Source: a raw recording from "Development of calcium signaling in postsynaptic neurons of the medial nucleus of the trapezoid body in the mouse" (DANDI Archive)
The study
The MNTB is an auditory brainstem relay of glycinergic neurons, each driven by a giant glutamatergic synapse, the calyx of Held. Calcium was imaged in slices from mice aged one day to three weeks, spanning hearing onset (about day 12), while receptor agonists or trains of electrical stimuli were given, to compare signalling across ages.

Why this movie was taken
It is one of many raw recordings in that age series, not selected for what it shows. Postnatal day 1 mouse, MNTB slice, GABA and glycine applied (the session label names only GABA); application times and doses are not stored. Widefield GCaMP fluorescence, brighter as calcium rises. Left: fluorescence at one fixed contrast, not bleach-corrected. Right: dF/F against each pixel's first 40 s, roughly bleach-corrected using regional fading up to the last 40 s, smoothed, background not subtracted; black -4.1%, dark grey no change, white +12.3%. 199 frames, about 3 s apart, 0 to 595 s; pixels binned 2x2; scale unknown. Motion is not corrected: paired light and dark edges suggest movement, slowly darkening cells may be bleaching, and bands or uniform shifts may be optical. The view may be rotated or mirrored.

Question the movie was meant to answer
Does calcium in MNTB cells at this age change during the recording with GABA and glycine application, and if so when, where and for how long?

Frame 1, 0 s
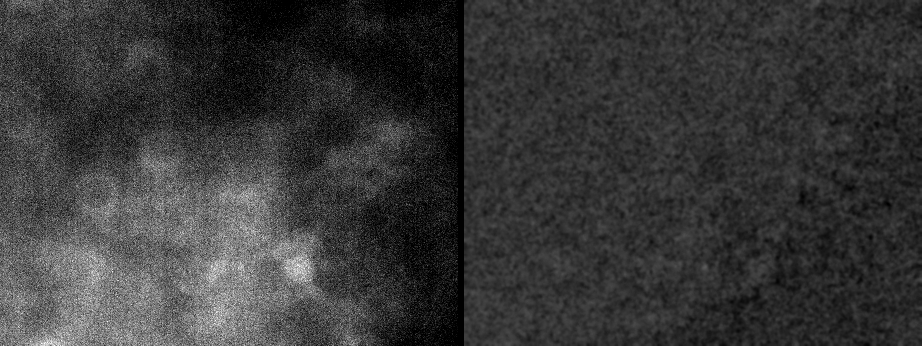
The MNTB neurons are at or near rest, with no cell standing out above its own baseline. GCaMP outlines a few blurred cell bodies: one soma appears as a ring around a darker centre, probably a nucleus that excludes the sensor, and one compact cell is much brighter than its neighbours. That brightness could mean more sensor, better focus or higher resting calcium, and a single frame cannot separate these. The diffuse glow around them probably mixes neuropil with out-of-focus cells. The dF/F is nearly flat, as expected inside the reference period; its slightly darker, grainier patch lies mostly over dim tissue and follows no cell outline, so it is weak evidence for a calcium drop.

In the mature nucleus, each neuron receives one calyx of Held and turns its glutamatergic drive into glycinergic inhibition. At postnatal day 1 calyces are generally not yet formed, and the neurons still receive small, immature inputs. In many neurons this young, NKCC1 keeps internal chloride high, so opening GABA-A or glycine receptors lets chloride leave and depolarises the cell, which can open voltage-gated calcium channels. The same conductance can instead shunt excitation. The agonists therefore test whether these transmitters raise calcium here, in which cells, and for how long.

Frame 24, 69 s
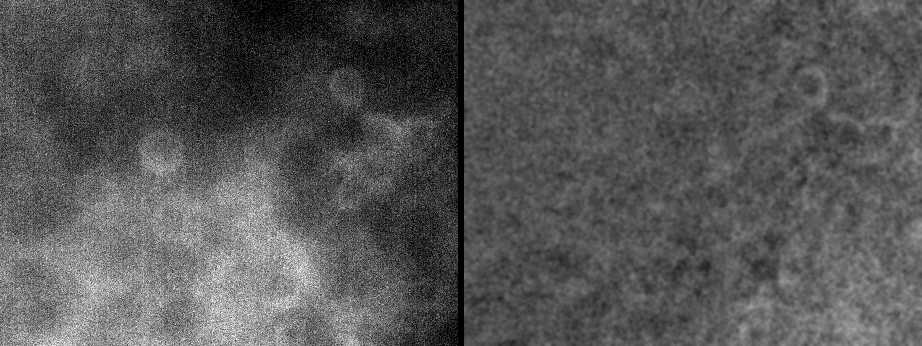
The MNTB neurons show no clear calcium response yet; most of the change looks like the tissue moving slowly through focus. Two round somata, one at the edge of the bright tissue and one in the dim region beyond it, gain crisp outlines over tens of seconds, while the ring-shaped soma seen at the start blurs away. The compact bright cell also fades, and a larger ring-like outline emerges in its place. This makes focus on a different cell layer a better explanation than falling calcium, and suggests that focus contributed to that cell's initial brightness.

In dF/F, the dim-region soma gains only a thin rim, and a neighbouring process gains a fine line. Calcium rising in cytoplasm around a nucleus could also make a ring, so a small rise there remains possible. The whole field, bright tissue as well as dim, brightens smoothly by about 2% from the first frame, slightly more in the dim tissue, so its early dark patch was probably the low end of this drift. A rise already under way at the start is more likely defocus or settling light than an agonist effect. No abrupt, shared somatic rise marks agonist arrival. Single frames at 9, 48 and 57 s lose a strip along one side, cells and neuropil alike, probably through an optical or camera fault.

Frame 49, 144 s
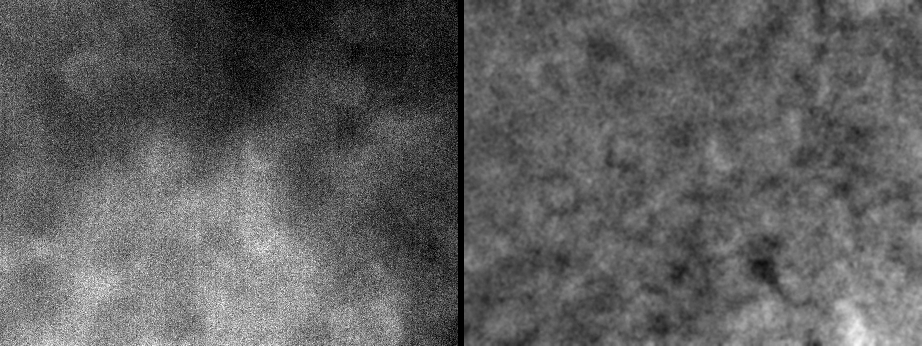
The MNTB neurons still show no shared, abrupt calcium rise; the tissue keeps drifting through focus, bringing different cells into view. Both round somata that had sharpened now blur. In dF/F the dim-region soma keeps a full rim until about 108 s, then only an arc, still visible at 141 s as the raw outline fades. Because rim and outline weaken together, the small calcium rise left open there now looks less likely. On the far side of the dim region a different soma comes into view from about 108 s as a bright arc.

One soma, probably the compact bright cell from the start, darkens gradually together with a curved neurite. A cell leaving the focal plane would leave this negative imprint of its baseline shape; bleaching or a real calcium fall could add to it. At the margin of the bright tissue a rounded patch, probably a soma, climbs throughout, from about 2 to 3% to about 6% above the rest of the field. A slow calcium rise is possible, but a cell coming into focus over what was dim background explains both its shape and its large fractional gain. If agonist has arrived, it has triggered no abrupt calcium entry across these neurons.

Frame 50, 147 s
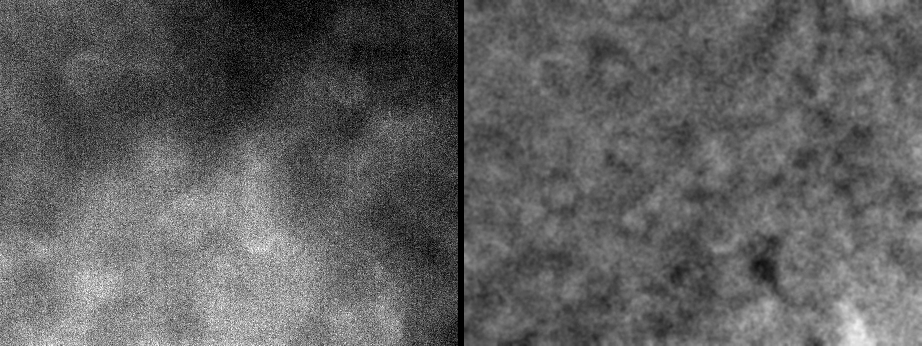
The MNTB neurons show no resolvable calcium change over these 3 s. The darkened soma with its neurite and the brighter soma at the tissue margin both hold their dF/F levels. Elsewhere the faint light and dark patches reshuffle without filling any cell body, and the differences are no larger than frame-to-frame noise. A slightly clearer rim on one round soma in the dim tissue is equally weak.

If GABA or glycine had just depolarised these cells enough to open voltage-gated calcium channels, many somata would probably brighten together within a frame or two, and none do. This does not show that the receptors are silent: the agonists may not have arrived, or they may be opening chloride channels that shunt the membrane or depolarise it too little to admit calcium. A weak rise in a few cells could also be hidden under the out-of-focus glow.

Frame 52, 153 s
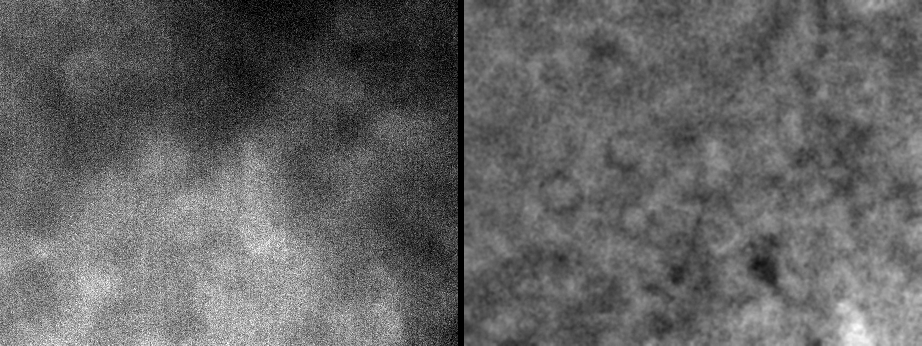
The MNTB neurons and the neuropil around them now brighten together more quickly, although no single soma stands out. Between 147 and 153 s the unmasked field gains about 0.3%, several times its earlier slow rate, and the gain is similar in bright and dim tissue and follows no cell outline. A diffuse calcium rise in neuropil or out-of-focus cells, perhaps as agonist enters, would look like this; so would a change in light, bath or focus. The other day-1 recordings of this series also brighten faster from about 150 s, which suggests a step in the shared protocol, but no drug times are stored.

At 150 s a straight-edged band of dimming crosses somata and neuropil alike along one side of the field, with a fainter one on the opposite side, and both are gone 3 s later. This is almost certainly an illumination or camera fault, since a real calcium fall would follow cell outlines. The brighter soma at the tissue margin and the darkened soma with its neurite keep their earlier levels relative to the field. A faint ring in the bright tissue is clearer at 150 and 153 s, but is too weak to separate cytoplasmic calcium from a slight change in focus.

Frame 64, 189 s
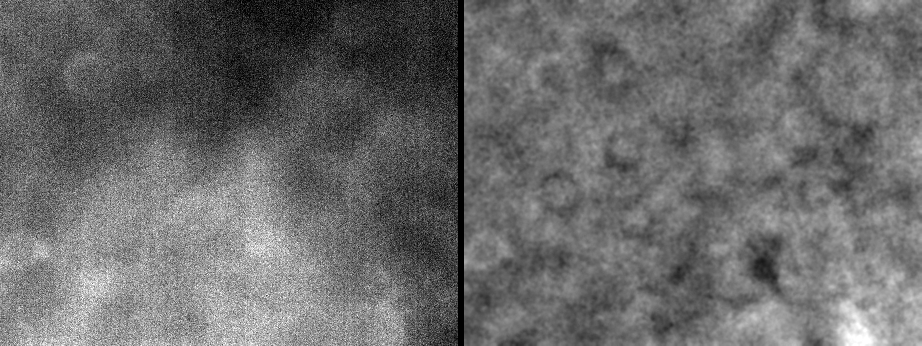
The MNTB neurons still show no shared rise confined to cell bodies; the diffuse brightening of the whole field slows after about 156 s but continues, reaching about 3% above baseline by 183 to 189 s. Somata and neuropil share it, so it may be calcium in neuropil and defocused cells, or an optical change.

Slow refocusing continues. The round soma that sharpened earlier in the dim region is now lost, while the soma on the far side of the dim tissue shows a crescent-shaped outline, clear from 162 to 189 s. In dF/F its bright arc is paired with a darker interior and opposite edge, and the cell as a whole gains nothing over its surroundings. Displacement explains this better than calcium entry, which should lift the cell body more fully.

A broad pale disc with a darker centre becomes more distinct in the dim tissue from about 159 s. It is more than twice the width of the somata and matches no cell in the raw fluorescence, so it is probably an out-of-focus optical feature.

The bright soma at the tissue margin edges up to its highest level, nearly 7% above the field, and the dark soma with its neurite deepens slightly, without a new step in either.

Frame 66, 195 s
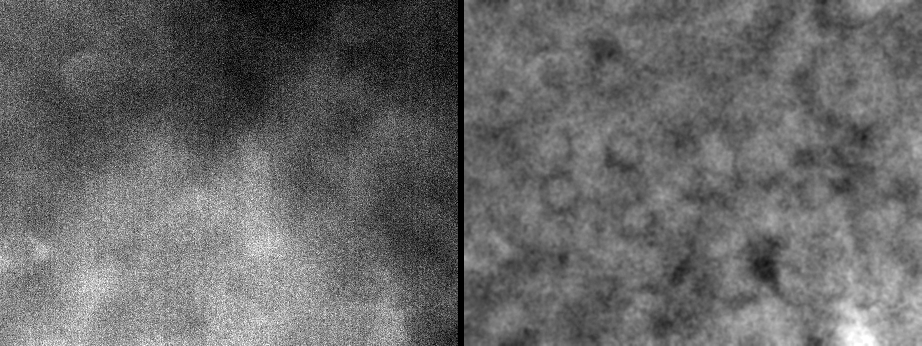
The MNTB neurons show no resolvable calcium response over these 6 s. One small soma-sized spot near the edge of the bright tissue shows a brighter centre above its dark crescent at 192 s, but the centre fades again by 195 s while the crescent stays. A light patch paired with a dark edge fits a cell shifting slightly. A brief calcium rise confined to that cell cannot be strictly excluded, but the change is close to the frame-to-frame flicker. Much of the field, somata and neuropil alike, also dims faintly at 192 s and recovers 3 s later, which suggests a fluctuation in illumination rather than calcium moving in many cells at once.

The bright soma at the tissue margin and the dark soma with its neurite both keep their levels. Neither looks like a transient that is now being cleared, which fits the earlier reading that lasting focal displacement contributes to both.

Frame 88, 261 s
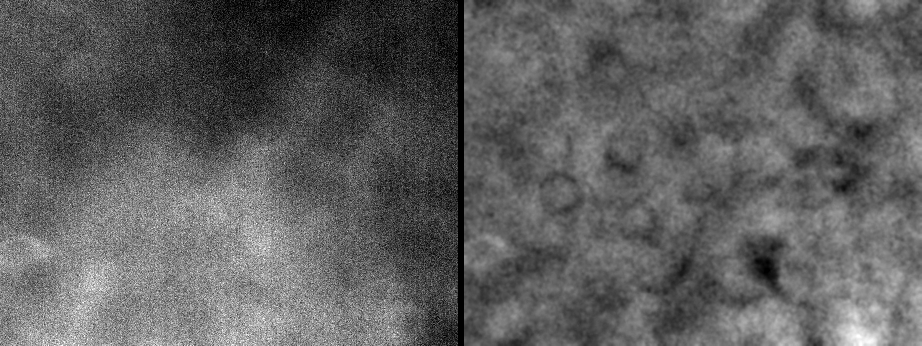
The MNTB neurons still show no abrupt shared rise over these 66 s, but the diffuse brightening of somata and neuropil together reaches its peak. The field recovers from one-frame dips at 198 and 204 s, climbs to about 3.3% above baseline at 237 to 240 s, and begins to ebb by 258 s. A slow calcium rise and recovery in neuropil or out-of-focus cells fits this shape, but so do changes in light or focus, and no cell body is outlined by it.

Individual cells keep moving through focus. The soma near the edge of the bright tissue that earlier had only a dark crescent shows a nearly closed dark ring from about 216 to 240 s; its thin-ringed neighbour keeps its outline. Loss of an in-focus cytoplasmic outline explains such rims better than falling calcium.

A soma at the side of the field grows slowly brighter than its surroundings, by about 1.4% at 240 s, while its raw outline sharpens. A local calcium rise is possible; a cell coming into focus accounts for both.

The apparent deepening of dark cells at 261 s is mostly a dimming of the whole frame by nearly 1%, lamp- or camera-like; beneath it the dark soma deepens only slowly. The bright soma at the tissue margin stays raised but has begun to sink.

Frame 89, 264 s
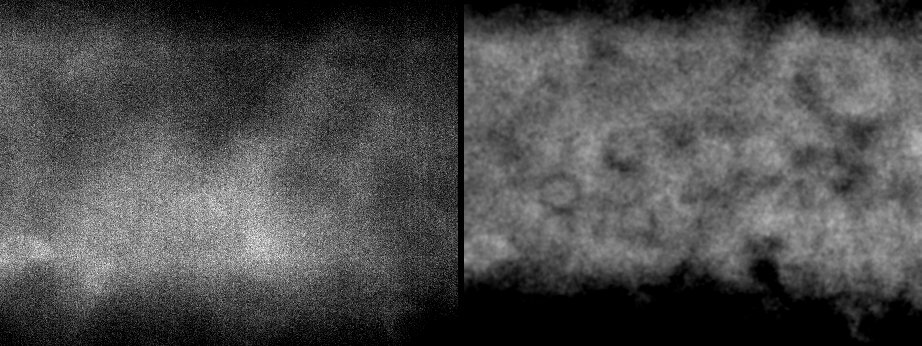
The MNTB neurons show no identifiable calcium response over these 3 s. Dark bands suddenly cover both the bright tissue and the dim tissue along two opposite sides of the field, cutting across somata and neuropil with nearly straight inner limits. Falling calcium should follow cells and their processes, so this is almost certainly an illumination or camera fault like the one at 150 s, only broader and deeper. Inhibition of every cell in two parallel strips, sparing those between, is not plausible.

Between the bands, the thin-ringed soma and its neighbour with the dark crescent keep their outlines, and the dark patches in the dim tissue persist, without any soma filling with signal. The dark soma lies partly within one band, so its apparent deepening cannot be read as lower calcium. The bright soma at the tissue margin is almost entirely masked, leaving only a faint lighter trace, so a calcium change there cannot be judged in this frame.

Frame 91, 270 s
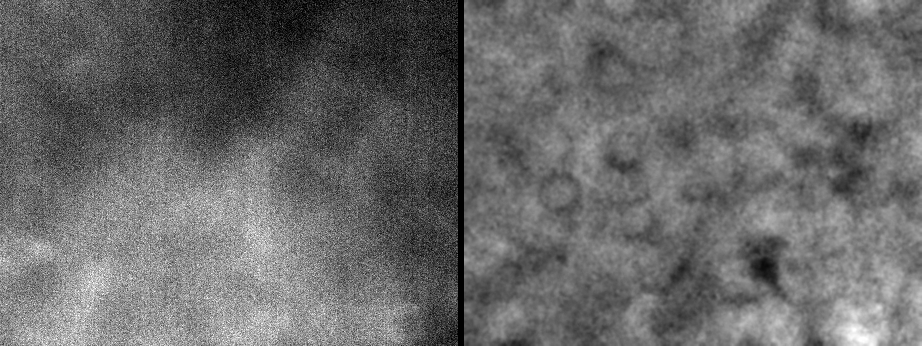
The MNTB neurons show no new calcium response over these 6 s, and the tissue hidden at 264 s reappears much as before. The dark bands last through 267 s and are gone by 270 s, restoring somata and neuropil together. Such an abrupt, strip-wide recovery supports the illumination or camera fault and argues against inhibition followed by calcium recovery.

Once unmasked, the dark soma and its neurite still show a deficit of their own, though much shallower than it looked under the band, so focal displacement or bleaching remains the likelier cause. The bright soma at the tissue margin is again clearly above baseline, which fits its lasting rise; a brief transient there during the masked frames would have been missed.

Between the bands, the thin-ringed soma and its crescent-edged neighbour keep their outlines throughout. Another soma in the dim tissue shows a slightly clearer dark rim, probably from a small focus shift, and no cell body fills with signal.

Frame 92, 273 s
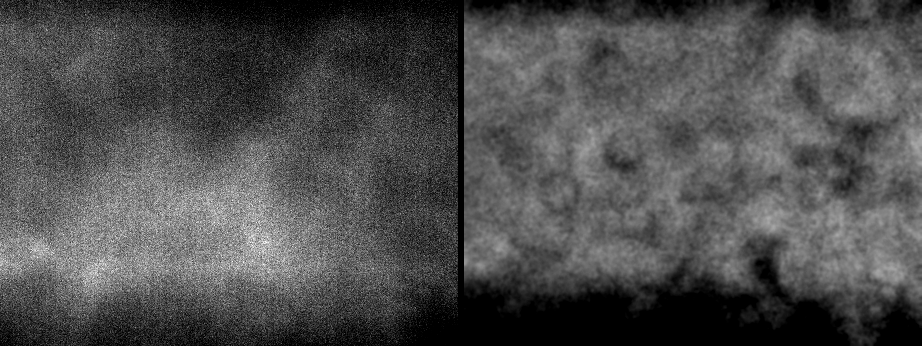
The MNTB neurons show no identifiable calcium response over these 3 s. The dark bands return along the same two opposite sides of the field, dimming somata and neuropil alike in both the raw fluorescence and dF/F. Agonist-driven inhibition would have to silence, release and silence again whole strips of tissue within seconds, so the recurrence strengthens the case for an intermittent illumination or camera fault. Tissue between the bands also dims slightly in every region at once, as a light fluctuation would do.

Between the bands, the soma with the dark crescent and the cluster of dark patches in the dim tissue keep their deficits, and no cell body fills with signal. The thin-ringed soma's outline weakens modestly; a slight focus change or noise could do this, and without a brighter cell interior it is not evidence of calcium entry. The dark soma and its neurite run into one band, so their deeper darkness is uninterpretable. The bright soma at the tissue margin is mostly masked, and its calcium cannot be judged here.

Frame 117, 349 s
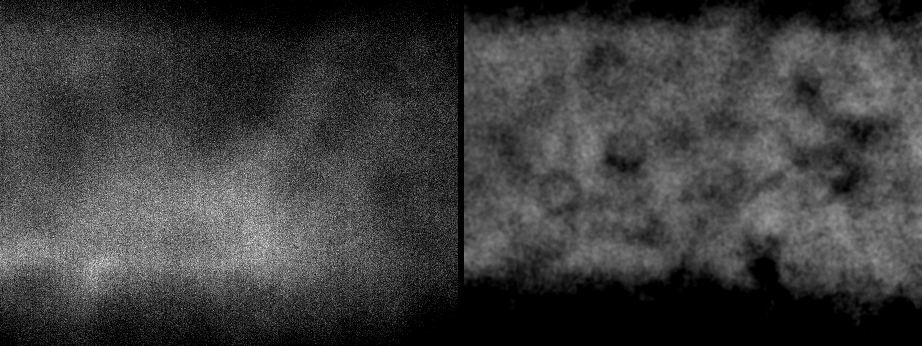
The MNTB neurons still show no shared calcium rise over these 76 s; instead the diffuse brightness shared by somata and neuropil ebbs, from about 3% to about 2% above baseline in unmasked frames. Slow calcium recovery could do this, as could bleaching, defocus or fading light. The dark bands come and go, absent at 298, 325 and 337 s but back at 349 s, when the tissue between them is also dimmer, which again fits faulty light or readout, not inhibition.

The soma with the dark crescent changes most. From about 300 s its deficit spreads from the lower edge across the cell, and by about 340 s it is a fuller dark disc, nearly 1% deeper relative to the field. A fall in cytoplasmic calcium could darken a cell body this way, but its raw outline is also fading into the background, so further defocus is likelier.

The bright soma at the tissue margin is still raised in unmasked frames but sinks slowly, from about 6 to 5% above the field. The dark soma keeps its deficit, with a shorter neurite trace, and the dark patches in the dim tissue deepen slightly, perhaps through the same drift. The thin-ringed soma keeps its outline with an unfilled interior, giving no sign of agonist-driven calcium entry.

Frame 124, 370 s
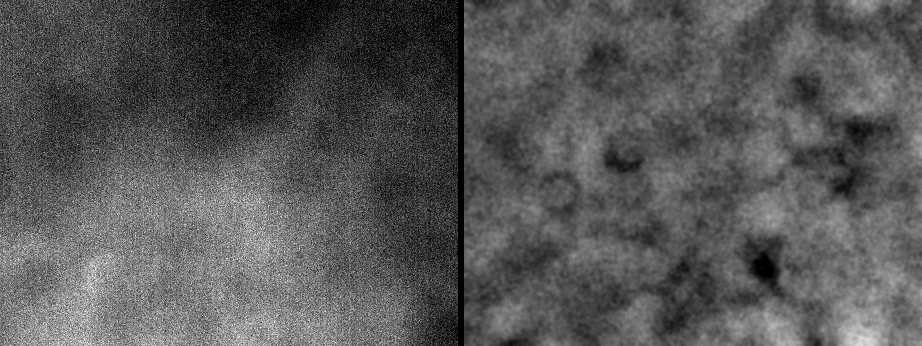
The MNTB neurons show no resolvable calcium response over these 21 s. The dark bands hide tissue along both sides of the field in the frames through 367 s, then lift together by 370 s. Somata and neuropil recover in one step, which again fits restored light or readout, not calcium returning to many cells at once.

Once unmasked, the bright soma at the tissue margin is still raised, at about 4.6% above the field, clearly less than before the bands began; it has been sinking smoothly, and a brief transient while it was hidden would have been missed. The dark soma keeps a compact deficit with a short trace of its neurite, but much of it now sits at the dark limit of the dF/F display, so small further changes there cannot be read. Nearby bright tissue shows patchy dimming, but the bands prevent dating its onset.

Between the bands, the thin-ringed soma varies slightly in clarity, and its crescent-edged neighbour finishes darkening into a fuller disc. Neither fills with signal, so agonist-driven calcium entry remains undetected there.

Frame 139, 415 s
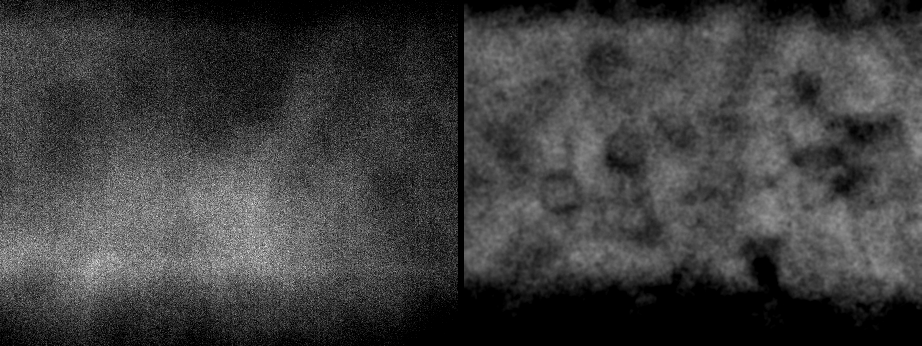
The MNTB neurons still show no shared calcium rise over these 45 s, and the cells that can be followed mostly hold their levels. The soma with the dark crescent is now a dark disc with its deepest deficit along the lower edge, and it neither deepens nor recovers; the clearer look of the disc at 415 s comes from a dimmed, banded frame, not from a new fall in calcium. A lasting loss of focus explains such a plateau better than a transmitter response, though a sustained low calcium level is not excluded. The thin-ringed soma keeps its outline without filling.

The bands strike again several times from 373 to 385 s and at 394 s. Where they lift, at 391 s and from 397 to 412 s, the bright soma at the tissue margin remains raised but continues its slow decline, to about 4% above the field, and the dark soma keeps its compact deficit with a neurite trace. Neither shows a step across the repeated masking, which fits slow focal displacement better than an agonist transient. At 415 s the bands return deeper, hiding the bright soma, so its calcium cannot be judged there.

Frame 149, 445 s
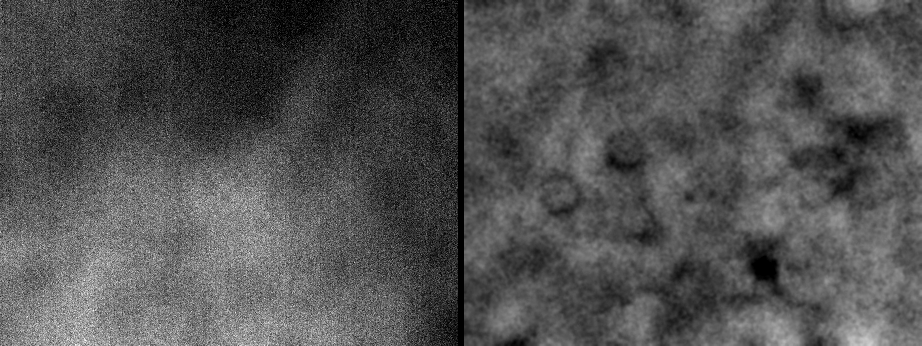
The MNTB neurons still show no shared calcium rise over these 30 s. The dark bands have lifted by 421 s and are absent from the later frames, so somata on both sides of the field can be followed again, and none fills with new signal.

The soma with the dark crescent remains a dark disc, deepest along its lower edge, at the same level as before and during the masked frame at 415 s. Nothing recovers there once the light returns, so the deficit is lasting, as expected for a cell that has left focus. The thin-ringed soma only varies in clarity, within flicker.

The dark soma holds its compact deficit and neurite trace, as far as the dark limit of the dF/F display lets it be followed, and the dark patches in the dim tissue also persist. The bright soma at the tissue margin reappears still raised, but lower than before, at a little under 4% above the field. Steady dark cells and a slowly sinking bright one favour focal displacement, with bleaching possibly contributing, over a GABA or glycine transient. A weak or sustained effect on resting calcium remains possible.

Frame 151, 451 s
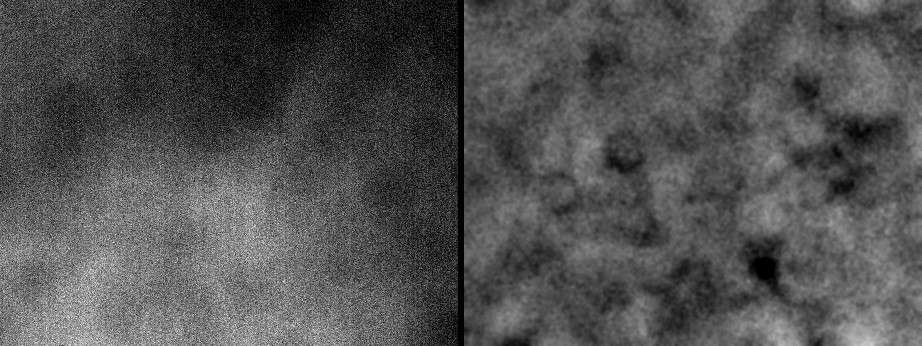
The MNTB neurons show no resolvable calcium response over these 6 s. The banding fault returns in the single frame at 448 s, hiding somata and neuropil together along both sides of the field, and is gone by 451 s. Unmasked tissue comes back at its earlier level, including the bright soma at the tissue margin, so nothing suggests that calcium entered or left those cells while they were hidden, though a very brief transient would have been missed.

The dark soma keeps its compact deficit and short neurite trace, and the crescent-edged soma keeps its dark lower rim. The thin-ringed soma's outline weakens at 448 s and is broken by 451 s, but its interior does not brighten. A slight focus shift or noise, as when it faded before, explains this better than calcium entry. The dark patches in the dim tissue look somewhat more fragmented, a change too small to read as recovering calcium.

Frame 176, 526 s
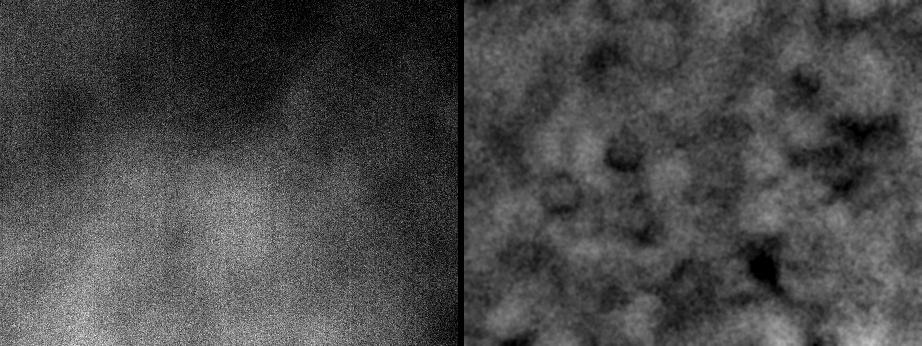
The MNTB neurons still show no shared calcium rise over these 75 s. These frames are free of banding, so somata across the field can be compared, and none brightens abruptly. The raw fluorescence fades gently across cells and neuropil, most simply through bleaching, and dips briefly everywhere at 523 s, as a light fluctuation would do.

One soma-sized pale disc beside the crescent-edged soma is already lighter than its surroundings at 451 s, gains a little until about 480 s and then holds to 526 s. Because the field is fading, much of this gain is relative. A small, sustained calcium rise in one cell is possible, but the very gradual course and blurred edge fit out-of-focus light at least as well.

The thin-ringed soma's outline is back by 454 s, so its break at 451 s was flicker. The crescent-edged soma holds its level. The dark soma with its neurite stays at the dark limit of the dF/F display, and the patches in the dim tissue persist. The bright marginal soma keeps sinking, from about 3.7 to 2.8% above the field, with no step. Such slow courses favour drift and bleaching over agonist transients, though a weak sustained effect cannot be excluded.

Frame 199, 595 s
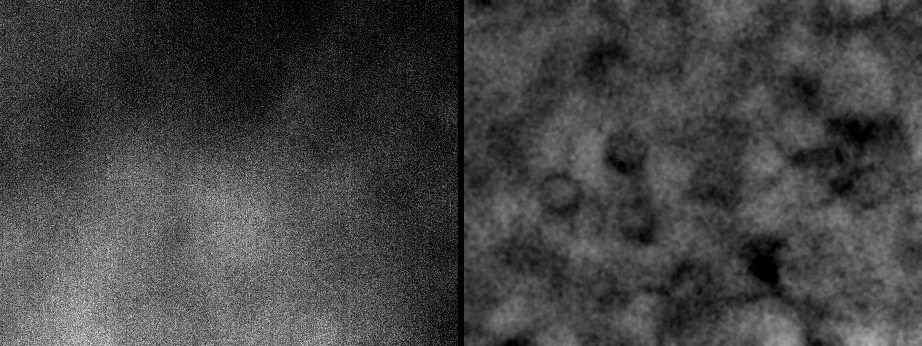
The MNTB neurons end the recording without a shared calcium rise: over these 69 s no soma brightens abruptly. The whole field sags further with several one-frame dips, and a band masks one side at 580 s. The pale disc beside the crescent-edged soma keeps its contrast, and the crescent-edged soma keeps its dark lower rim. A smaller soma nearby shows a more complete dark ring, and the thin-ringed soma fades around 583 s then sharpens again, as slight refocusing or noise would produce. The bright marginal soma sinks to little over 2% above the field, about a third of its peak.

Across the whole movie, no abrupt response of cell bodies to GABA or glycine can be identified. The one shared change is a diffuse brightening of somata and neuropil that quickens at about 144 to 156 s, peaks near 240 s and then subsides. It could report weak calcium in neuropil and defocused cells, or an optical change. Chloride channels may also have opened, shunting the membrane or depolarising it too little to admit calcium. Transients during masked frames, weak responses under the out-of-focus glow, or slow changes distorted by bleach correction could also have been missed.

